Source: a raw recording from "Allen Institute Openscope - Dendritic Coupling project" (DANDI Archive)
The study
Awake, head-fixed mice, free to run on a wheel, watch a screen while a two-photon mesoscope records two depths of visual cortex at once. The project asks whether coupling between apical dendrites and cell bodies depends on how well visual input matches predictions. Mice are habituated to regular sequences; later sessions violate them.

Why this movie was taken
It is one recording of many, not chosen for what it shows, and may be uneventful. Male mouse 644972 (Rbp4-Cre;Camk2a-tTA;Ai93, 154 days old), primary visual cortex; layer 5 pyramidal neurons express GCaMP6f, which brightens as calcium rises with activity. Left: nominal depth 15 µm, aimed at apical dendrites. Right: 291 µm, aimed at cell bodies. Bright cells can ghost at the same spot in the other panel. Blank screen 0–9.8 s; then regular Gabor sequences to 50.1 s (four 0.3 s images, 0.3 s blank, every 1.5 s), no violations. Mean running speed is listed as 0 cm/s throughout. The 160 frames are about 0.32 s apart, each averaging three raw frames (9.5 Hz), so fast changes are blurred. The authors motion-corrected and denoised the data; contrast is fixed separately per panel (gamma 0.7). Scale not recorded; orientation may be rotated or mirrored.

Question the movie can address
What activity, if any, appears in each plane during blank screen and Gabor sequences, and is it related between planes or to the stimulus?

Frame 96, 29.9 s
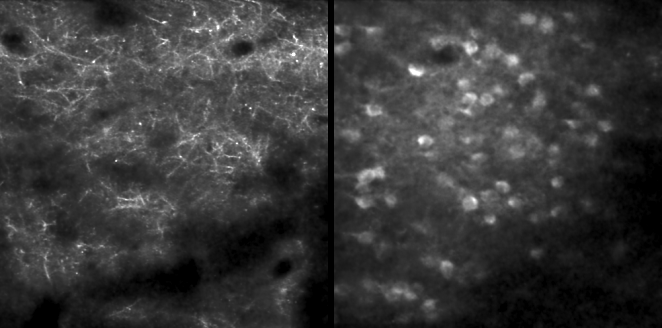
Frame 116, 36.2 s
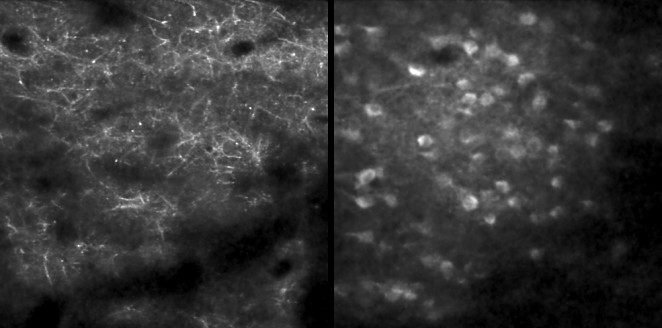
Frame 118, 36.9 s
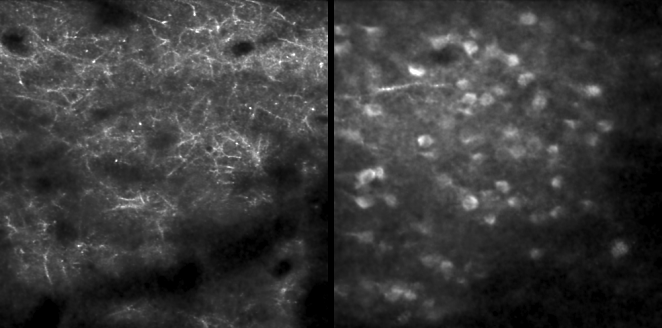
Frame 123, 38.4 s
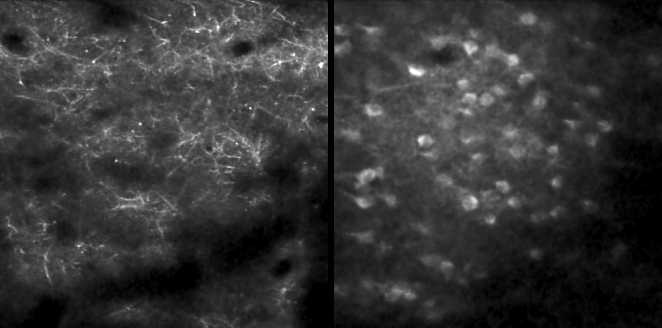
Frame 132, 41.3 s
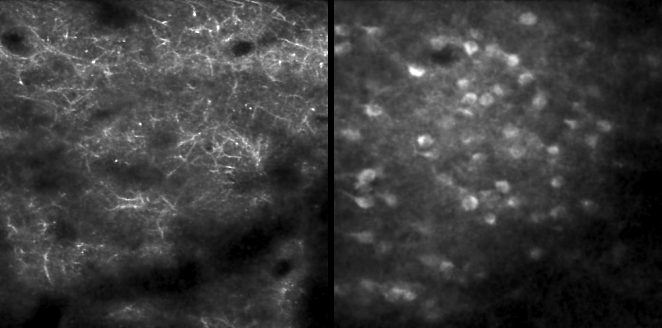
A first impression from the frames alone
A tuft bundle that brightens just before a soma lies almost directly above that soma. Seen: the bundle brightens at 34.0-34.4 s, and the ring-shaped soma that fired at 5.4 s rises one frame later, at 34.7 s. Judged by eye from the contact sheets, bundle and soma sit at nearly the same spot in their panels, which the notes did not point out. Established: layer 5 apical dendrites run roughly vertically, so a tuft above its own soma is expected, but the matching spot is also where ghosting occurs. Inference: this may be the best candidate in the movie for one cell seen in both planes. Against ghosting, the bundle is branched rather than ring-shaped and leads by a frame. Against parentage, the notes record no bundle flare with the soma's stronger 5.4 s event, when a forked branch elsewhere lit up instead. One soma paired with two distant tufts suggests at least one pairing is chance.

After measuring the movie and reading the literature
Dendrite flash above a neuron is probably coincidence
A branch cluster near the brain surface really does light up about a third of a second before a cell body directly below it, but it joins in only one of that cell's four firings in three recordings, so the cluster most likely belongs to another neuron.

The tests that would settle which branches belong to this cell, a traced trunk and unmixed full-session recordings, cannot be run on this clip. The verdict rests on when things brighten.

The observation is real. In the shallow plane a compact dendritic bundle brightens at 34.0-34.35 s, and a round cell body at nearly the same panel position, centres about 6 px apart, peaks one frame later at 34.66 s. The soma is at baseline in the bundle's first bright frame, the tissue shifted by no more than 0.05 px, and the bundle is branched and extends beyond the soma's outline, so it is neither lateral motion nor a ghost. Ghosts do exist here: the soma leaves a faint patch inside its own outline during its stronger event. Three-frame averaging and denoising limit the precision of the lead but would not create it.

The suggested meaning, one neuron seen at both depths, is not supported. The soma has four clear events: two in this movie and one in each of two later sessions of the same field. The bundle flares with one of the four. At the stronger 5.4 s event its pixels outside the soma outline change by about 3 units or less, against about 50 at 34 s. In later sessions it does not stand out when the soma fires, though slightly different depths weaken that evidence, and part of it fires once with the soma quiet. Six near-coincident event pairs overlie each other; five look like ghosts and the bundle is the only other, where shifted or rotated controls give about 0.83.

A somewhat better candidate lies 90-145 px to the side. Outlined from the first event alone, a diagonal branch has its top frame within one frame of the soma peak at each of the three remaining events; displaced outlines managed all three in 0 of 600 placements, and none of 52 other dendrites managed two. Several results go against it: responses on later days are small, event maps are mixed (p = 0.21 and 0.04), the fork that lit with it misses the soma event in rec_15984430 in 81 of 81 placements, and one alternative alignment abolishes the diagonal's response there. I give this pairing about 55%.

Published work on traced layer 5 neurons in this area found nearly all tuft events accompanied by somatic ones, while weaker somatic events often fail to reach the tuft (PMC6974354). The diagonal resembles that within this movie; the bundle does not. No paper on this dandiset was found.

Conclusion, limited to this one pair: a real single coincidence, probably between different neurons (about 80%). The cause of the bundle's flare is untested.

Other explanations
1. Same neuron, a dendritic calcium spike in the bundle leading the soma: about 8%. For: overlying position, one-frame lead. Against: no flare at the stronger first event, 0 of 2 later events, and the diagonal competes for the soma. PMC6974354 finds that large somatic events are those expected to reach the tuft; the bundle does the opposite. The lag alone does not exclude it.

2. Ghosting between planes as cause of the main event: about 2%. For: ghosts are real here; inside its own outline the soma leaves +37 and +17 raw units at frames 18-19 in the dendrite panel, and other cells look similar. Against: the bundle is branched, reaches beyond the soma outline, and is bright at frame 109 when the soma is at baseline. In reverse, bundle +58 units gives about +4 over background in the deep panel, far below the soma's +117. Ghost could slightly contaminate bundle pixels inside the outline at frame 111.

3. Different neurons sharing an input (genuine co-activity): about 9%. Deep sites at (118,116) and tuft sites at (66,35), (36,62), (7,74) also brighten at frames 110-111. One event cannot separate this from chance.

4. Motion or focus: about 1%. Lateral shifts at most 0.05 px; axial movement was not measured directly.

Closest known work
Nearest: PMC6974354 (passages opened). Mouse V1 layer 5; soma, trunk and tuft imaged semi-simultaneously in sparsely labelled, reconstructed neurons. 98.6% of tuft events had a somatic partner, about 60% of somatic events reached the tuft, small ones attenuating. Same: cell class, area, indicator family, question. Different: identity was traced there; here labelling is dense and untraced. The diagonal, strong with the larger soma event and weaker with the smaller in this movie, resembles that pattern; across days it does not scale (largest soma event, small branch response). Its largest examples of coincident peaks are 1 s apart, so a one-frame lag does not exclude one cell. Left as new: nothing general, only the description of this one pair.

PMC10192216 (passages opened): same mouse line and institute, earlier dataset; matches segments across days and notes how hard it is to return to the same plane. No soma-tuft pairing in the passages read.

PMC10860604 (passages opened): same programme; somata and dendrites not from the same neurons.

PMC4481152 (not opened; search entry only): review of thick-tufted layer 5 anatomy.

Beaulieu-Laroche et al. 2019, seen only as cited in PMC6974354: 83.9% of dendritic events paired with somatic ones.

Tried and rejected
- Motion, or a ghost of the soma, as cause of the bundle flare: rejected on shift, shape and timing.
- A constant ghost ratio between planes: not usable. The soma's ghost was about 3 units at frame 17 and 37 at frame 18 while the soma was high at both; two of four reference sites had almost no deep signal. Denoising may contribute (inference).
- The left soma at (30,201) as parent of the fork: it peaks at frame 15, the fork at 18, and it is silent at 109-112.
- The blurred deep site at (115,122) as parent of the bundle: peaks at frame 110 (z 5) but flat at 109, so not preferred.
- Stimulus locking not tested: two soma events, one in the blank period, are too few.
- Position transfer to other days used texture matching; the diagonal matched poorly in rec_15984430 (0.44), so the fork's offset was used; with its own offset the response vanishes.
- My first draft's plain sentence said five soma firings; the count is four.

